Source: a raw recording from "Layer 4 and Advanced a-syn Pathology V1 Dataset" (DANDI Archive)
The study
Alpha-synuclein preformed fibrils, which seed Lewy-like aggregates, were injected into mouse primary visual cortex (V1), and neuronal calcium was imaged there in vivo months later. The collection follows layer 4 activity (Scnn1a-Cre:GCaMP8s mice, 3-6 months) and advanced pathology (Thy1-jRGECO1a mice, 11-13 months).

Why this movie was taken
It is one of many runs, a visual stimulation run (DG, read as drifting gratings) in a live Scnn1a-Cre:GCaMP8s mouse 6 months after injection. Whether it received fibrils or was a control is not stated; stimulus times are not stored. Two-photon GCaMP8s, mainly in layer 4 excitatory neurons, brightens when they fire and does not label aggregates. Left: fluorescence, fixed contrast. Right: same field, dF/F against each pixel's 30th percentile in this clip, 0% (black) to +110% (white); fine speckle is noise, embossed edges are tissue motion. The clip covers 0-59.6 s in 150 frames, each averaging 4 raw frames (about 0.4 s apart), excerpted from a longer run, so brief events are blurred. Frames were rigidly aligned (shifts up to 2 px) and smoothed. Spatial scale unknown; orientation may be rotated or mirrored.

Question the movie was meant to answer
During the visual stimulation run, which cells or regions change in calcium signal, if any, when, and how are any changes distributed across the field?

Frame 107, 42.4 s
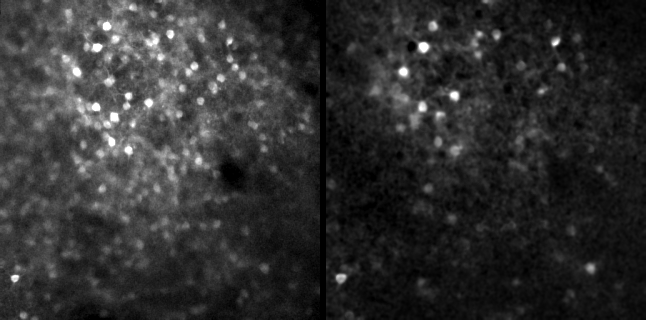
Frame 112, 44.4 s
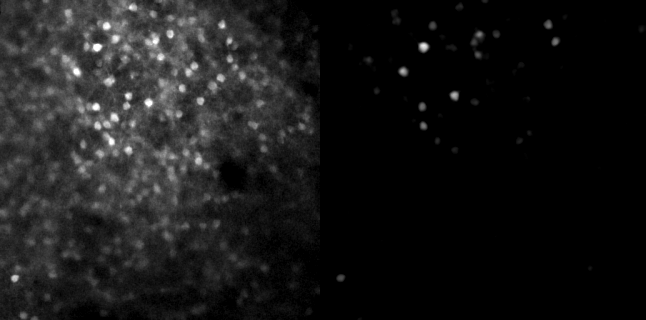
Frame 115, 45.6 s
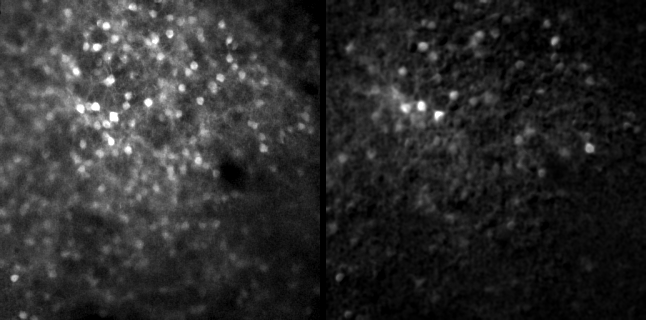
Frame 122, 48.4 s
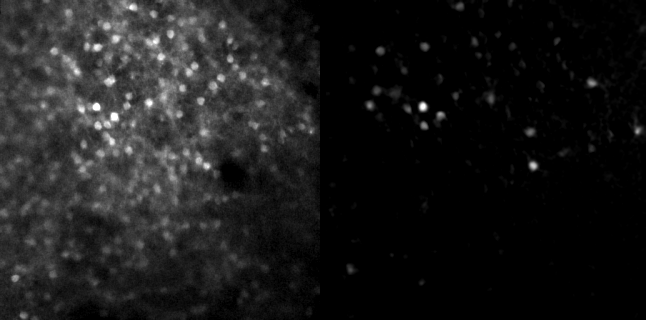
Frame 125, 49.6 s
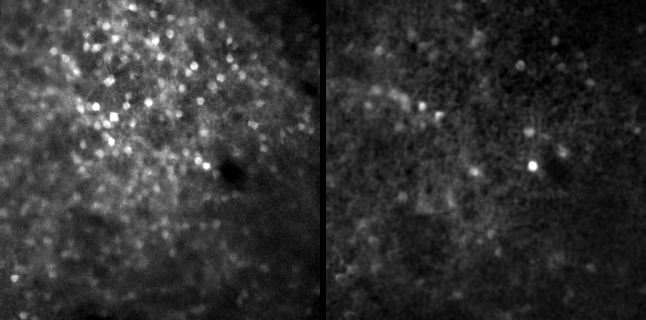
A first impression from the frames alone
A multi-cell pattern from 42.4 s seems to recur at 54.4 s, three 4 s cycles later. The close-ups at 42.4-44.4 s and 54.4-56.0 s show somata in the same relative positions: an upper-flank cell, a mid-group cell, a central flank cell and weaker cells below them. The same dark hole lies beside the upper soma in both. The sets are not identical: the very bright upper soma of 42.4 s is only moderate at 54.4 s, and the lower-flank cell that dominates 54.4 s is not prominent at 42.4 s. The notes called the 54.0 s set new. If cycles are 4 s, a partial repeat at 12 s could be the same orientation drifting the other way, a repeated condition, or spontaneous reactivation of a recurrently connected group. It might allow stimulus identity to be inferred without the missing log.

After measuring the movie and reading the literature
Partly shared active neurons, not a distinctive recurrence
Some brain cells that light up about 42 seconds into the clip light up again about 12 seconds later (9 of the 25 and 23 cells that rose), but those cells are also active more often than most at other times, so the overlap is no more than the best of many comparisons would give and does not show that the same picture or cell group came back.

First, what could not be tested: stimulus times are not stored, only 60 of 150 s were available, and no spontaneous run of this field could be opened. Cause is therefore inferred.

The first reader saw real cells. At 41-45 s and 54-56 s the same four named neurons (upper bright, upper-flank, mid-group, central-flank) are bright at identical positions, with residual movement of at most about half a pixel and no duplicated frames. The result holds in the dF/F panel, so left-panel clipping does not create it. Averaging four raw frames could merge brief events, but would not invent somata.

What is not shown is a distinctive recurrence. The brightest neurons of the second epoch (lower flank, lower right, beside the vessel) are silent in the first. By a rise threshold, 9 neurons are shared between sets of 25 and 23; by mean activity, 4 between 20 and 11. Once each neuron's overall activity is accounted for, 5.2 and 3.3 are expected. The first excess is nominal (p = 0.017) but unremarkable among 78 pairs (P = 0.85); the second is nil (p = 0.42). The nine shared neurons rise in 3.9 of 14 cycles on average against 2.1 for active neurons generally. All four named cells are also active in the next cycle. Correlation measures rank the pair between 4th and 18th of 78.

Evidence for the reader: it is the most similar of 11 three-cycle pairs, it exceeds shuffles that treat cells as independent, and the second epoch's best earlier match is around the first. The reverse fails: the first set matches frames 12-17 better. Lag 3 has no advantage on average in this movie or in any of five others, and equally similar pairs occur in all five, one of them spontaneous. Onsets are roughly 31-33 frames apart rather than 30.2, which is weak evidence.

A 4 s rhythm is in the pixels: 4.03 s here, 3.97 s in another run of this mouse and 4.08 s in a second mouse. It is not the dominant period in the other two stimulation runs or the spontaneous run. Calling it the grating cycle is inference.

The simplest account is that often-active cells join several patterns. The nearest paper reports that about 54% of an ensemble's active neurons belong to other ensembles, and around 90% of layer 4 neurons respond to gratings. A related stimulus remains possible (about 17%), as does a repeat in too few cells for these measures to catch. Stimulus identity cannot be inferred from this resemblance, and nothing bears on fibrils because this mouse's treatment is unknown.

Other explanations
A. Related stimulus (opposite drift, neighbouring orientation, repeated condition): about 17%. For: 4 s cycle in the pixels; excess overlap p = 0.017 by one rule; window 135 matches the first epoch best. Against: no lag-3 structure (degree-corrected mean z 0.27 by one rule, -0.61 by the other), later onset in the second cycle, higher pairs elsewhere. Untestable without the log.

B. Spontaneous reactivation of a recurrent group: about 5%. For: similar pairs occur in another mouse's spontaneous run. Against: most members change, and shared cells are active between the epochs. No connectivity was measured.

C. Motion, focus, averaging or display producing the whole resemblance: about 3%. For: slow drift with a distinct block at frames 52-82; left panel clips; averaging 4 raw frames blurs brief or separate events together; the 30th-percentile baseline depends on this clip. Against: compact somata, residual shift at most about 0.5 px, and the right panel ranks the pair the same (5 of 78).

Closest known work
Nearest: PMC11015011 (opened, passages). Layer 2/3 mouse V1, eight randomly ordered grating directions; 54 +/- 4% of an ensemble's coactive neurons are shared with other ensembles. Same: partly shared active sets during visual stimulation. Differs: layer, known stimulus times, many trials. Left as new: nothing beyond one unlogged layer 4 example.

PMC8376248 (opened, passages): recurring ensembles in layer 2/3 V1, spontaneous and evoked, by Jaccard similarity (> 2/3 to group frames) against shuffles. Same: recurrence of coactive sets. Differs: many repeats, long sessions, no fibrils.

PMC7092962 (opened, passages): around 90% of layer 4 neurons respond to gratings; population bandwidth 32.4 degrees in superficial layer 2, 42.6 in layer 4. Same: layer and stimulus class. Differs: tuning, not recurrence.

PMC8643497 (opened, passages): striatal fibril seeding raises pairwise correlations in S1 during whisking. Same: fibril model, in vivo imaging. Differs: area, no gratings, no recurrence.

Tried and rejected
1. Left-panel amplitudes alone: bright somata clip at 255; repeated on the right panel, which has its own +110% ceiling.
2. Raw cycle correlation: dominated by slow drift and commonly active cells; cell means and the first component were removed.
3. Independent circular shifts as the main null: too lenient, because they destroy shared modulation; replaced by shuffles keeping cell and cycle totals.
4. Following the same cells into other movies of this mouse: no registration.
5. Reading out a stimulus order: mouse 1152 has a lag peak near 80-81 frames (0.14), so the measure can return a peak, but the main movie has similar small peaks at 70, 80, 90 and 100. That the peak is an eight-condition repeat is a guess.

